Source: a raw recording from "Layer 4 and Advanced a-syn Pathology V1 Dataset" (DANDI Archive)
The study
Alpha-synuclein preformed fibrils, which seed Lewy-like aggregates, were injected into mouse primary visual cortex (V1), and neuronal calcium was imaged there in vivo months later. One set covers layer 4 (Scnn1a-Cre:GCaMP8s mice, 3-6 months after injection), another advanced pathology (Thy1-jRGECO1a mice, 11-13 months).

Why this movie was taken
It is one of many runs collected to follow V1 activity; nobody chose it for what it shows. Live Scnn1a-Cre:GCaMP8s mouse 1087, 3 months after injection; fibrils or control is not stated. The run is labelled DG, read as drifting gratings; stimulus times are not stored. Two-photon imaging of GCaMP8s, targeted mainly to layer 4 excitatory neurons; it brightens when they fire and does not label aggregates. Left: fluorescence, fixed contrast. Right: dF/F in the same field against each pixel's 30th percentile in this clip, 0% (black) to +48% (white); speckle is noise, embossed edges are motion. Excerpt of raw frames 692-1291 of 1500 (10 Hz), 4 averaged per frame: 150 frames, 0.4 s apart, 0-59.6 s of clip time. Rigidly aligned and smoothed; bleaching uncorrected. Scale not recorded; the view may be rotated or mirrored.

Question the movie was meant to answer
Which cells in this field change in fluorescence during the visual stimulation run, when, and how are any changes distributed in space and time?

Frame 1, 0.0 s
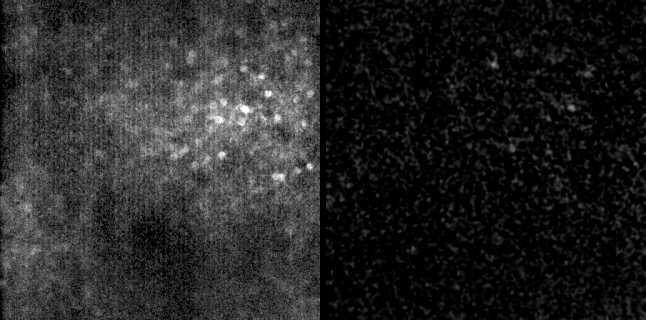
Layer 4 excitatory neurons of primary visual cortex are the main input stage of this circuit: they receive visual drive from the thalamus and pass it to other layers, chiefly the superficial ones, while local inhibition limits how many fire together. When one spikes, calcium enters through voltage-gated channels, binds GCaMP8s and raises its fluorescence; pumps, exchangers and buffers then lower calcium again, so a brief burst usually fades within about a second. In mouse V1 many cells prefer particular grating orientations or directions, so a drifting grating should recruit scattered subsets. The experiment asks how such activity fares where alpha-synuclein fibrils may have seeded aggregates, but aggregates are unlabelled here and this animal's treatment is unknown.

At this moment the population is mostly near its baseline. The brightest somata cluster in one part of the field, yet most barely register in dF/F, so their brightness probably reflects expression, focus or steady calcium more than a current response. Only a few soma-sized spots rise modestly above the speckle, separated from one another, consistent with weak, sparse firing or the tail of earlier transients. The dim zone beside the cluster could be a vessel's shadow, sparse expression or a focal-plane difference; it cannot be read as neuron loss.

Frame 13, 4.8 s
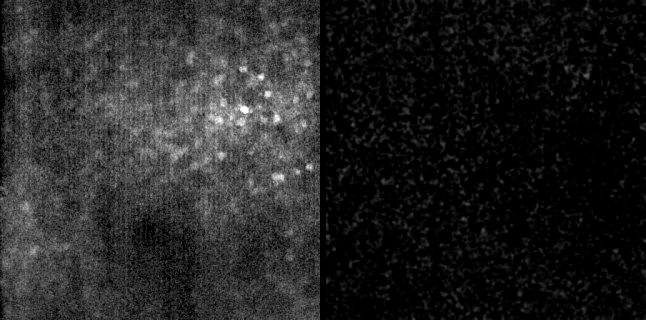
Layer 4 stays sparsely active: the cells that were slightly raised at the start settle back toward baseline within about a second, as expected once a brief burst ends and calcium is cleared. Against that quiet background, one neuron at the upper edge of the bright cluster rises above its surroundings at 2.0 s, peaks again as a soma-sized dF/F spot around 3.2 s, is still raised at 4.0 s and is almost lost in the speckle by 4.8 s. With a weak spot at about the same place at the start, this points to repeated bursts. Its neighbours stay near baseline, so it probably received input they did not share, or was closer to threshold. Without stimulus times, a grating response cannot be separated from spontaneous firing.

A faint, field-wide rise, strongest near 2.0 s and gone by 4.0 s, includes the dim zone and has no cell outlines. It may be diffuse neuropil activity, but a small focus or brightness shift would look the same, so it is not evidence of population recruitment.

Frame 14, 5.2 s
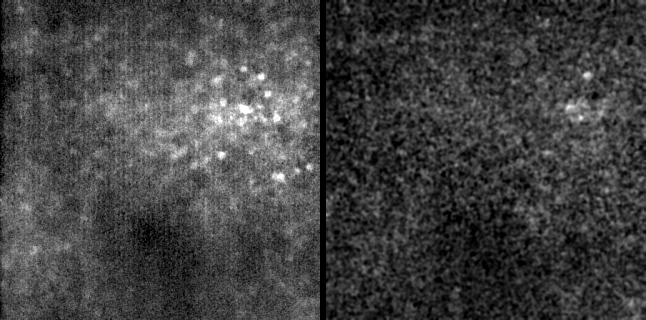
A small group of layer 4 neurons inside the bright cluster becomes active together, probably sharing a burst of thalamic or local excitatory input. Within one 0.4 s step, at least two soma-sized peaks appear side by side in the cluster's centre, joined by a diffuse rise that may come from neuropil or out-of-focus cells. A stronger compact spot brightens above them, at the place of the cell that peaked near 3.2 s, so that neuron has probably fired again. Most other bright somata gain little beyond their surroundings, so recruitment remains local and selective. A grating onset could cause this, but so could spontaneous activity.

dF/F also lifts across nearly the whole field, less in the dim zone. Neuropil input could contribute, and a small focus change is not excluded. One bright soma beside the active group stays black in dF/F: in raw fluorescence it rises with its surroundings but remains at or below its own baseline, so it is probably silent rather than dimmed. Only the local peaks are good evidence of firing.

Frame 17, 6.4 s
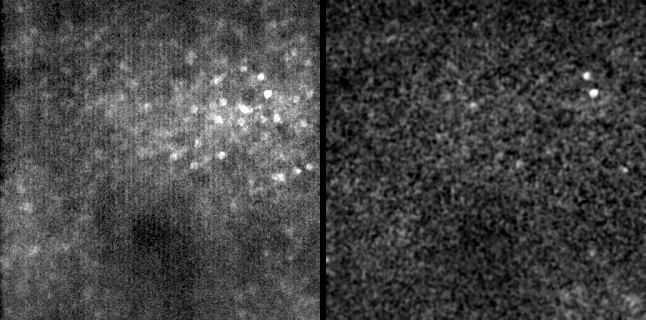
Activity moves from the central group to individual neurons nearby, so different layer 4 cells are firing in turn rather than as one block. The central peaks shrink to a diffuse remnant by 5.6 s and are nearly lost by 6.0 s, as calcium is cleared after a brief burst. The neuron above them instead stays raised in every frame to 6.4 s, longer than one short transient, so it probably keeps spiking. Just beside it, a second soma jumps from below baseline at 6.0 s to the strongest peak here at 6.4 s, suggesting a burst within that step. Neighbours can thus have quite different timing.

That second soma is the one that stayed black at 5.2 s. It remains at or below its baseline through 6.0 s while the field is still lifted around it, which fits a cell at rest beneath a baseline raised by frequent firing. A distant soma outside the cluster shows weak peaks at 5.6 and 6.4 s; other faint spots at 6.4 s are tentative.

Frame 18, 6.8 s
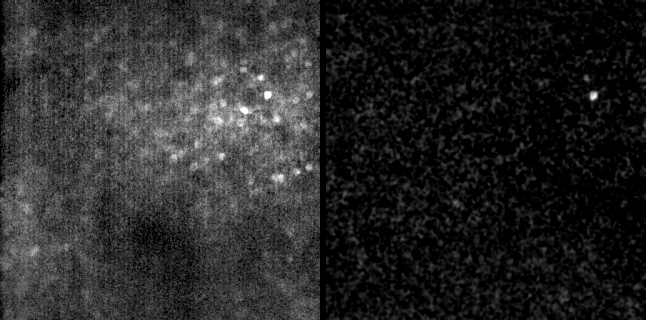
The second neuron's calcium stays high while its neighbour's falls, so the two adjacent layer 4 cells, both raised at 6.4 s, now part ways. The second remains the one strong soma-sized peak, still far above baseline 0.4 s after it appeared. GCaMP8s falls quickly once firing stops, so this cell has probably kept spiking, though the tail of a large burst could look the same over one step. The neuron above it drops to a faint remnant, ending a run of raised frames that began at 5.2 s, as expected if its firing has slowed or stopped and calcium is being cleared. The weak distant soma is also lost.

dF/F drops across the whole field at once, dim zone included, and both neurons shift slightly in the same direction, so brain movement or a focus change probably contributes. That may exaggerate the upper cell's fall, but it makes the second cell's persistence more convincing as local activity.

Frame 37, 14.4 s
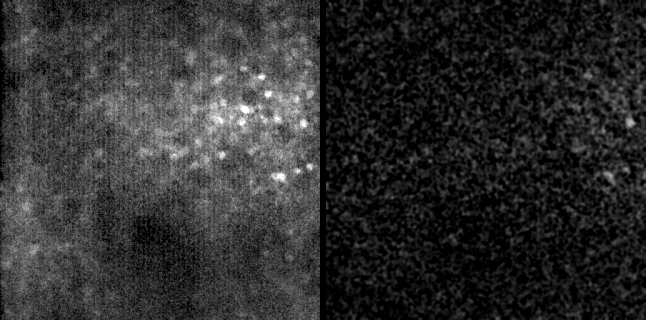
Layer 4 recruits its widest ensemble so far, then returns to sparse firing. The second neuron is still raised at 8.0 s, alongside a bright soma at the cluster's centre, then is almost lost at 8.4 to 8.8 s. Over those same steps other cells switch on in turn, and by 9.2 s the second neuron is back, joined by at least five others: two on the cluster's far flank, one near its lower edge with the strongest peak, and two outside it beyond the dim zone. Silent cells lie between them, so shared input probably drove a scattered, selective set, as gratings can in mouse V1. A spontaneous event remains possible.

Most of these cells stay raised at 10.4 s, although the field-wide lift of 9.2 s has gone, so their signals are local. Being raised 1.2 s apart suggests sustained or repeated spiking, and the second neuron's gap suggests separate bursts rather than one long discharge. By 12.0 s the ensemble has faded. Different lone cells then rise weakly at 12.0 and 13.2 s, and a cell at the cluster's outer edge, weakly raised at 10.4 s, is active again at 14.4 s. The crescent in the nearby lower group may be movement.

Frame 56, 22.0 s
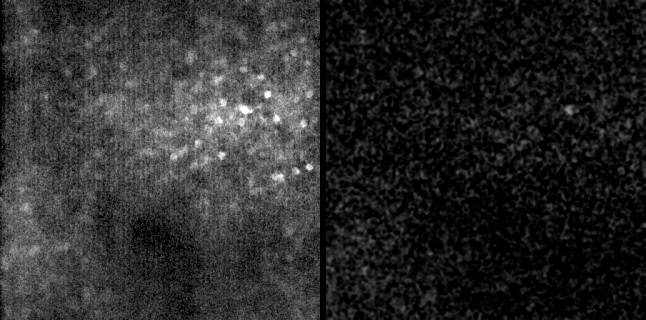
Layer 4 goes through two brief bouts of firing with partly shared membership, then becomes nearly silent. By 15.6 s the neuron at the cluster's upper edge, the one active at 3.2 and 5.2 to 6.4 s and faintly raised at 14.4 s, gives the strongest peak, with at least four weaker somata in and beside the cluster's centre. dF/F also lifts across the field, but these peaks stand well above it. By 16.8 s only the upper-edge neuron is clearly raised, so it probably fired more or for longer.

At 18.4 s the balance changes: a central-group neuron on the outer side, modest at 15.6 s, now dominates with a cell farther out, while another responds on the opposite flank. Two central cells reappear weakly. The low background makes this good evidence of local firing. Different inputs, such as a new grating direction, could reweight the group, but spontaneous activity could too.

Only faint spots remain from 19.6 s. One is the second neuron of 6.4 to 10.4 s, weakly raised until about 20.4 s, so it has probably fired a little; almost nothing is left at 20.8 s, and one central soma rises weakly at 22.0 s.

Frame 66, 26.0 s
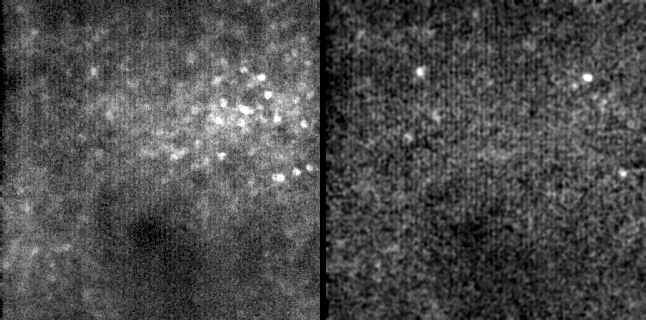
Layer 4 fires through one neuron almost alone, falls quiet, then recruits a scattered set of cells. The second neuron of 6.4 to 10.4 s is at a strong soma-sized peak from 22.4 s, while the central soma that rose at 22.0 s is still weakly raised. It stays strong to 23.2 s, is much weaker by 24.0 s and has gone by 24.8 s, consistent with a burst of about a second followed by calcium clearance. No soma is clearly raised at 24.8 or 25.2 s.

By 26.0 s the upper-edge neuron just above it, which led the 15.6 s bout, is active together with a cell at the cluster's lower outer edge and another far across the field; weaker spots lie near both the upper and the distant cell. Such separated cells probably share input, perhaps a grating onset, though spontaneous activity is equally possible. dF/F also lifts field-wide, least in the dim zone, so neuropil, movement or focus may contribute; the three strong peaks stand well above it, whereas the weaker ones are tentative.

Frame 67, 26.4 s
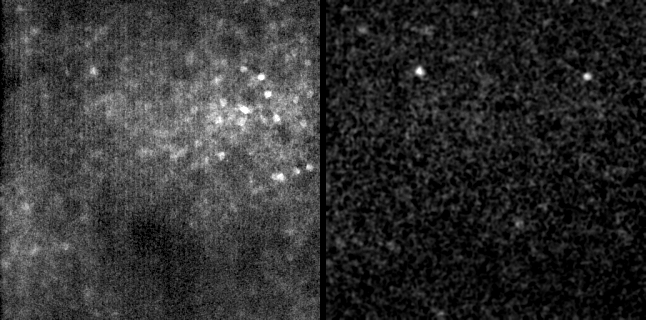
The scattered layer 4 set splits by duration, as its members probably received different amounts of drive or stopped firing at different times. The distant neuron and the cell in the upper cluster both stay strongly raised, and neither has weakened relative to its own surroundings, while the lower outer-edge cell falls into the speckle within 0.4 s. That fast loss fits a short burst followed by calcium clearance. The two persisting neurons have probably kept spiking, although the slow tail of a larger burst could look similar over one step.

The field-wide lift also vanishes, so neuropil activity, movement or focus may exaggerate the outer-edge cell's fall. The two remaining somata stand out against this darker background, which strengthens the case that their signals are local firing. The weaker spots beside them at 26.0 s are lost and remain unconfirmed. A faint new spot below the cluster, near the dim zone, is tentative.

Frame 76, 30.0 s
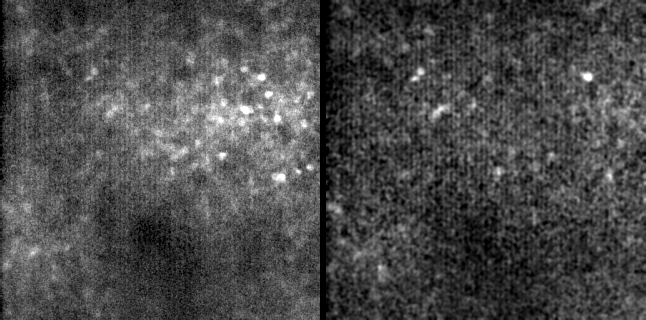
Layer 4 falls nearly silent, then partly re-forms the group that fired at 26.0 s. By 27.2 s the distant and upper-cluster neurons have almost lost their signals, as expected when spiking ends and calcium is cleared, although a field-wide drop exaggerates their fall. The cluster's brightest central soma then rises weakly at 28.0 and 28.8 s, joined at 28.8 s by one above it.

By 29.6 s the distant neuron, another near it and a cell at the cluster's lower edge are raised. The upper-cluster neuron jumps to the strongest peak at 30.0 s, probably a fresh burst. The lower outer-edge cell of 26.0 s stays silent; a weaker spot lies instead on a bright soma beside it. Renewed co-recruitment of two members after about four seconds suggests shared input, though without stimulus times it cannot be tied to a grating.

The later field-wide lift, weaker in the dim zone, may include neuropil. At 30.0 s the distant signal has two separate peaks about a soma apart where 26.0 s showed one, so a cell adjoining the distant neuron has probably joined it.

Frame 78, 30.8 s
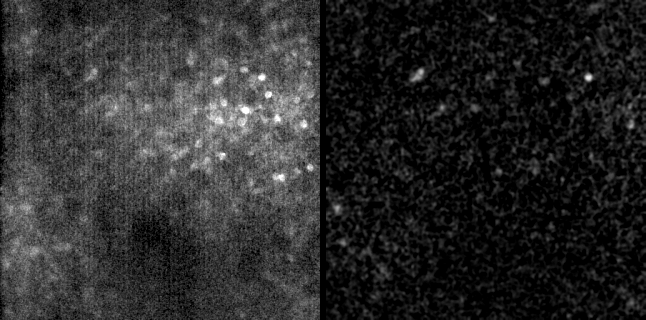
The re-formed layer 4 set thins to its most persistent members, probably because drive to the others was briefer or weaker. The upper-cluster neuron stays intense through 30.4 s and is smaller but still clear at 30.8 s, so its burst probably continued past 30.0 s and is now slowing. The distant neuron and its adjoining cell also persist, the adjoining cell being the stronger at 30.4 s, while the other cell near them shrinks to a faint spot. The bright soma on the cluster's lower outer side is already weaker at 30.4 s, before the field-wide lift ends, which fits a short burst better than a focus change alone. A weak spot at the cluster's outer edge lasts from 30.4 to 30.8 s, a possible late recruit.

The lift collapses at 30.8 s just as several somata sharpen into rings, with GCaMP8s in cytoplasm around a darker nucleus; a focus shift therefore probably contributed. The distant signal stays elongated in this sharper view, as two adjoining cells would, although a soma with a process is not excluded.

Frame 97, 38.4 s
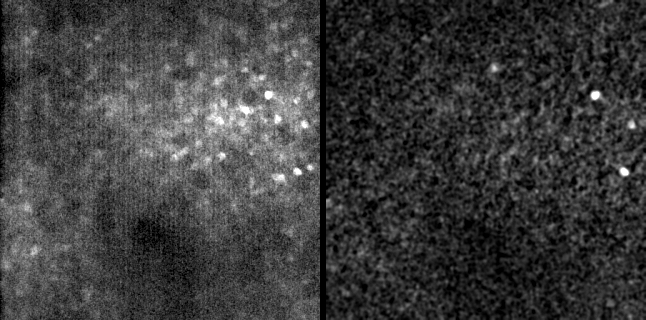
Layer 4 goes quiet, then fires through one persistent neuron before a small, scattered set joins it. By 32.0 s the upper-cluster and distant neurons are only faint remnants, and by 33.2 s no soma is clearly raised, although a field-wide drop deepens that silence.

From 34.0 s the neuron just below the upper-cluster cell, the one that fired at 6.4 to 10.4 s and almost alone at 22.8 s, is intensely active. It stays strong to 36.4 s, weakens between about 36.8 and 38.0 s, then is strong again at 38.4 s. One brief burst cannot explain this; repeated or fluctuating firing probably does.

A cell at the cluster's lower outer edge, the same that fired at 9.2 and 26.0 s, is only faintly raised at 34.4 and 36.0 s, becomes strong by 37.2 s and remains so. A weaker cell above the cluster's inner side strengthens by 38.4 s, when the outer-edge cell also returns, supporting its tentative activity at 30.8 s. Staggered onsets suggest different drives or thresholds, with no grating timing to test this. The late field-wide lift may be neuropil or focus.

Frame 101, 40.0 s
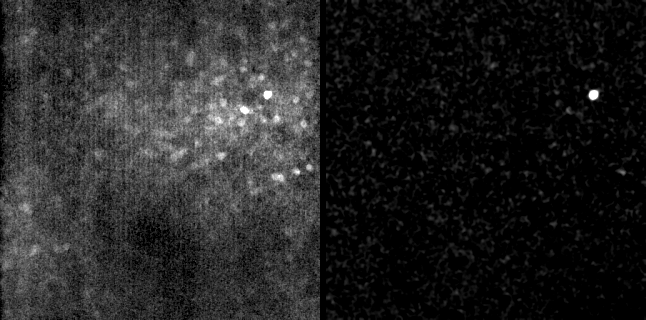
The scattered layer 4 set collapses back to one neuron, as its members drop out in turn, probably because their drive ended at different times. The outer-edge cell is nearly lost by 38.8 s. The cell above the cluster's inner side holds weakly to 39.2 s and is gone by 39.6 s. The lower outer-edge neuron fades more gradually, from strong at 38.8 s to a scrap at 40.0 s, which fits slowing spikes or clearance of a larger calcium load.

The neuron active since 34.0 s does the opposite: its soma-sized peak stays at the display ceiling and broadens by 39.6 to 40.0 s, although the field-wide background falls. Clearance alone would not do this, so it is probably still firing, perhaps harder. Sustained preferred-grating drive or strong intrinsic excitability could explain it; this cannot be linked to fibrils.

The background drop, probably partly focus, may exaggerate the other cells' losses. A faint spot below the persistent neuron at 39.2 s is tentative.

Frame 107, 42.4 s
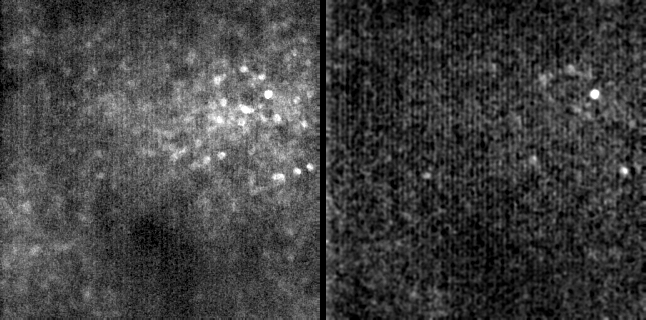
One layer 4 neuron stays active while a second rejoins it, so persistent and intermittent firing now run side by side. The persistent neuron, raised since 34.0 s apart from a dip near 37 to 38 s, remains a strong peak in every frame. Its GCaMP8s signal would have decayed well within this time, so it is probably still spiking. Its dF/F is at or near the display ceiling, which hides changes in rate.

The lower outer-edge cell, almost lost at 40.0 s, rises modestly at 40.8 s, dims with the background at 41.2 s, then strengthens from 41.6 s to a clear peak at 42.0 s and looks weaker by 42.4 s, suggesting renewed firing. A cell far across the field appears at 42.0 s and is fainter by 42.4 s, probably a short burst.

Lateral brain movement smears the persistent cell at 41.6 s and stripes the field at 42.0 to 42.4 s. Several cluster somata also sharpen at 42.4 s, so the new weak spots above and below the cluster may be either focus or early recruitment.

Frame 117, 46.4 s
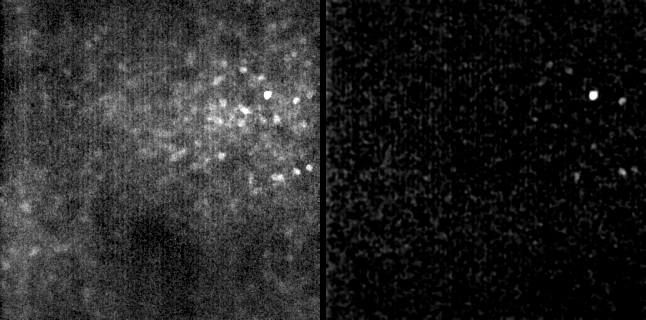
Layer 4 recruits a compact local set around the persistent neuron, then relaxes back toward that cell. At 42.8 s one neuron in the cluster's upper part, weakly raised at 42.4 s, becomes strong, so that early spot was probably recruitment, and it is still raised at 43.2 s. At 43.6 s an arc of about four upper somata is raised, and a cell at the outer edge, level with the persistent neuron and distinct from the one active near 38 s, joins them. At 44.4 s the uppermost and outer-edge cells are the strongest recruits, although the background has fallen, so these are local calcium signals.

By 45.2 s the upper arc is only a remnant, as after a short burst, whereas this outer-edge cell persists more weakly to 46.4 s. The lower outer-edge cell returns at 44.4 s and again, modestly, by 46.4 s, suggesting intermittent firing, though movement around 43.6 s may deepen its gaps. The persistent neuron stays near the display ceiling throughout, so it probably keeps firing. Neighbours may share input without sharing its duration; grating drive cannot be tested.

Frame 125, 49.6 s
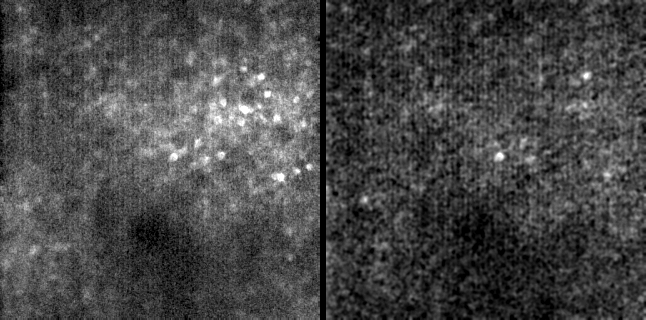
Layer 4 shifts its activity to other cells as the persistent neuron finally falls quiet after about 15 s. That neuron is still intense at 47.6 s, clearly weaker at 48.0 and 48.4 s, and lost by 49.2 s. Its absence in the raised background of 49.6 s argues against defocus, so its firing has probably slowed and then stopped, with calcium cleared. The upper-cluster neuron just above it rises at 47.6 s, is stronger by 48.4 s, weakens, then brightens again at 49.6 s. This handover could reflect changed input or local inhibition, but neither is measured.

The outer-edge cell fades by 48.0 s; the lower outer-edge cell strengthens at 46.8 s and is lost by 48.4 s. One central soma appears only at 48.0 s. After a diffuse rise nearby at 49.2 s, a neuron at the cluster's lower inner edge jumps to the strongest peak at 49.6 s, probably a burst. The field-wide lift then, weakest in the dim zone, makes fainter spots tentative.

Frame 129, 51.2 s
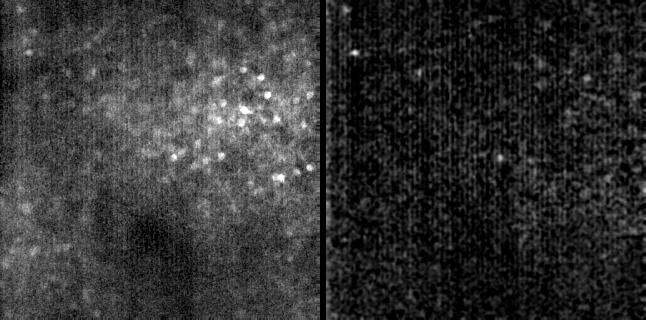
Layer 4 widens its activity from the cluster to a scattered ensemble, which then fades to a few members. By 50.0 s three neurons far from the cluster rise together within one 0.4 s step, the middle one strongest; the one nearest the cluster is the distant neuron of 26 and 30 s. The upper-cluster and lower inner-edge neurons stay intense, so the distant neuron is again active alongside the upper-cluster cell. At 50.4 s the bright soma on the cluster's lower outer side, first raised at 49.6 s, and weaker somata in the upper and outer cluster are also raised. Near-simultaneous onset across such distances, with silent cells between, suggests shared input; a grating or a spontaneous event could supply it.

The five main neurons remain raised at 50.8 s, so their firing probably lasted beyond a single short burst. By 51.2 s the strongest distant neuron is still clear and the others are faint, consistent with slowing spikes and calcium clearance. The whole field darkens at once, however, so focus or brightness probably exaggerates this fall. A spot beyond the dim zone, seen at 49.6 s, persists weakly to 50.4 s, making brief real activity there more likely.

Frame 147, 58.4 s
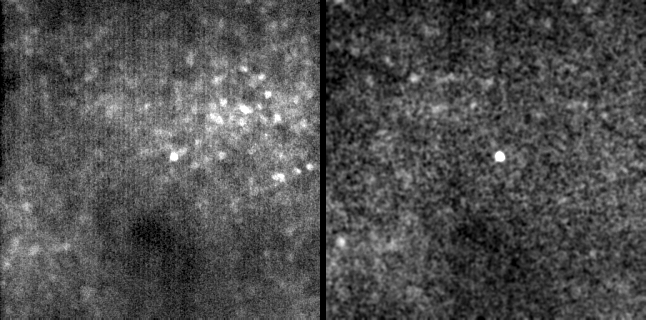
Layer 4 drops from the 50 s ensemble into a mostly quiet spell, then one neuron fires strongly. The distant neurons are faint or lost by 52.4 s, as expected once firing stops and calcium is cleared. The brightest central soma gives a strong, brief peak at 52.0 s that is already weaker at 52.4 s, probably a short burst, and the bright soma on the cluster's lower outer side is weakly raised then. Only a trace of the latter is left at 53.6 s. From 54.8 to 57.2 s the one clear event is a soma on the far side of the dim zone, well away from the cluster, which rises alone at 56.4 s and is lost 0.4 s later.

The lower inner-edge neuron, prominent around 50 s, rises from 58.0 s and reaches the display ceiling by 58.4 s, and its soma brightens plainly in raw fluorescence too. This is probably a fresh burst, with its neighbours far less affected. The soma beyond the dim zone is raised again. Shared input, perhaps a grating, or spontaneous firing could recruit both.

A strong field-wide lift, weakest in the dim zone, may include neuropil activity, but movement or focus could contribute, so the faint scattered spots remain tentative.

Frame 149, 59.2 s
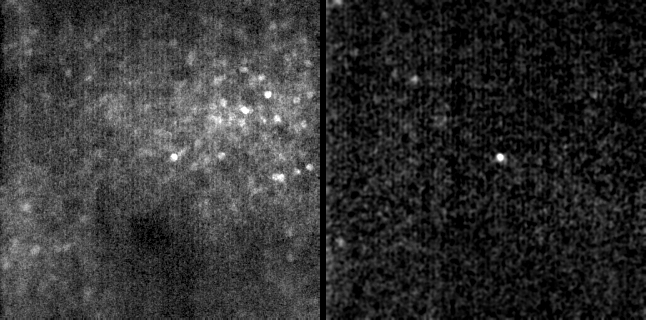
Layer 4 briefly adds one neuron, then returns to sparse firing led by the lower inner-edge cell. That cell stays at the display ceiling at 58.8 s and is smaller but still strong at 59.2 s, so its burst probably continued past 58.4 s and is now slowing, although clearance of a large calcium load could look similar. In the upper outer part of the cluster, the neuron that was active from 34 to 48 s shows a clear dF/F peak only at 58.8 s and is almost lost 0.4 s later. This time it fits a short burst, but an embossed arc beside it suggests slight movement may contribute.

The soma beyond the dim zone fades steadily, probably as its firing ends. A distant spot seen faintly at 58.4 s, at the place of the cell adjoining the distant neuron at 30 s, is sharper at 58.8 s and still weakly visible at 59.2 s, so this one, which I called tentative, is more likely real activity. The field-wide lift collapses over the same steps, so focus or neuropil may exaggerate the fading, but it strengthens the case that the remaining peaks are local.

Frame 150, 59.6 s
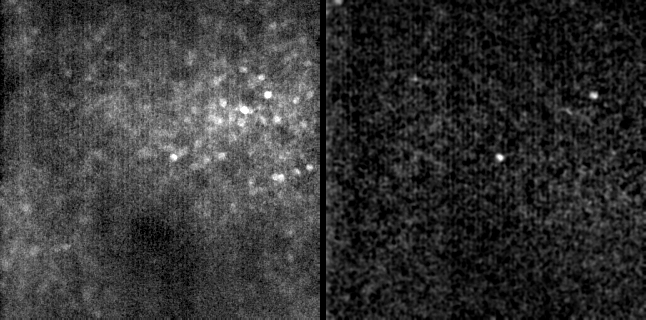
Layer 4 ends the clip in sparse firing, with one neuron still active and a second probably rejoining it. The lower inner-edge cell remains a strong, slightly smaller peak 1.2 s after it was first seen at the display ceiling. Its firing has probably continued or slowed gradually, though clearance of a large calcium load remains possible.

In the upper outer cluster, the formerly persistent neuron jumps from the speckle to a compact peak centred on its cell body, as it did at 58.8 s, so a second short burst is likely. Thin arcs along nearby central somata again indicate slight movement, as at 58.8 s, so part of both peaks could be displacement of a bright cell. The soma beyond the dim zone is lost and the distant spot nearly so, as expected after firing stops, although cells around that zone also blur in raw fluorescence, so a focus shift may contribute.

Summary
Layer 4 excitatory neurons receive thalamic drive and pass it on through V1. When they spike, calcium enters and GCaMP8s brightens; as calcium is cleared, the signal fades. Firing here was sparse and kept changing membership, with silent cells between active ones. A small central group fired at 5.2 s, a wider ensemble at 9.2 to 10.4 s, and partly overlapping sets at 15.6 and 18.4 s. A distant neuron and an upper-cluster neuron fired together at 26.0 s and again by 30.0 s. The cell just below the latter stayed active from 34.0 to about 48.8 s, apart from dips, while neighbours joined briefly, including an upper arc at 43.6 s. This same cell had fired at 6.4 to 10.4 s and 22.4 to 24 s, and rose again at 58.8 and 59.6 s. Another scattered ensemble, with the distant neuron in it, formed at 50.0 to 50.8 s, followed by a mostly quiet spell and a strong burst in a lower inner-edge cell from 58.0 s.

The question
The movie answers this partly. It shows clearly that a minority of somata change, mostly in the bright cluster, with others far across the field. Most events last one to a few seconds; one neuron is active for about 15 s. The best evidence is at 10.4, 18.4, 30.8, 46.4, 50.8 and 59.6 s, when local peaks stand out against a low or falling background. Not every bright outer-edge spot is one cell: that at 14.4, 30.8 and 38.4 s lies apart from that at 43.6 to 46.4 s. Timing is not random: about two thirds of local onsets fall within 40% of a 4 s cycle (for example 14.8, 18.0, 22.4, 26.0, 30.0, 34.0 and 58.4 s). That hints at stimulus pacing, but without stimulus times no single change can be assigned to a grating, and without known treatment or labelled aggregates, none to fibrils.

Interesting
1. One neuron stays active for about 15 s while its neighbours come and go, and bursts before and after. This could be strong drive or high excitability; it outlasts several 4 s cycles, so one preferred grating fits less well. I am confident of the long signal, not the cause. Aligning deconvolved traces to stimuli, repeating blank runs and comparing fibril with control mice would test it.

2. Every clear rise of the distant neuron (26.0, about 30 and 50.0 s) comes while the upper-cluster neuron is raised, though the latter also fires without it. This suggests shared tuning or connectivity. Confidence is low to moderate, because the pair was picked afterwards and there are only three events. Correlations across all 1500 frames, tested against time-shuffled traces and tuning curves, would show whether they form a repeatable ensemble.

3. Field-wide lifts accompany several ensembles (9.2, 26.0, 50.0 and 58.4 s) and follow the same 4 s rhythm, weakly here. Three other grating-labelled recordings of this dataset show it too, and two spontaneous runs do not, so stimulus-paced neuropil input is plausible. The dim zone gains least, which argues against uniform light leaking from the screen, but stimulus-linked movement or focus remains possible. Confidence is moderate for the rhythm, low for its cause. Stimulus logs, axial motion, pupil, running and a calcium-insensitive reference would separate these.

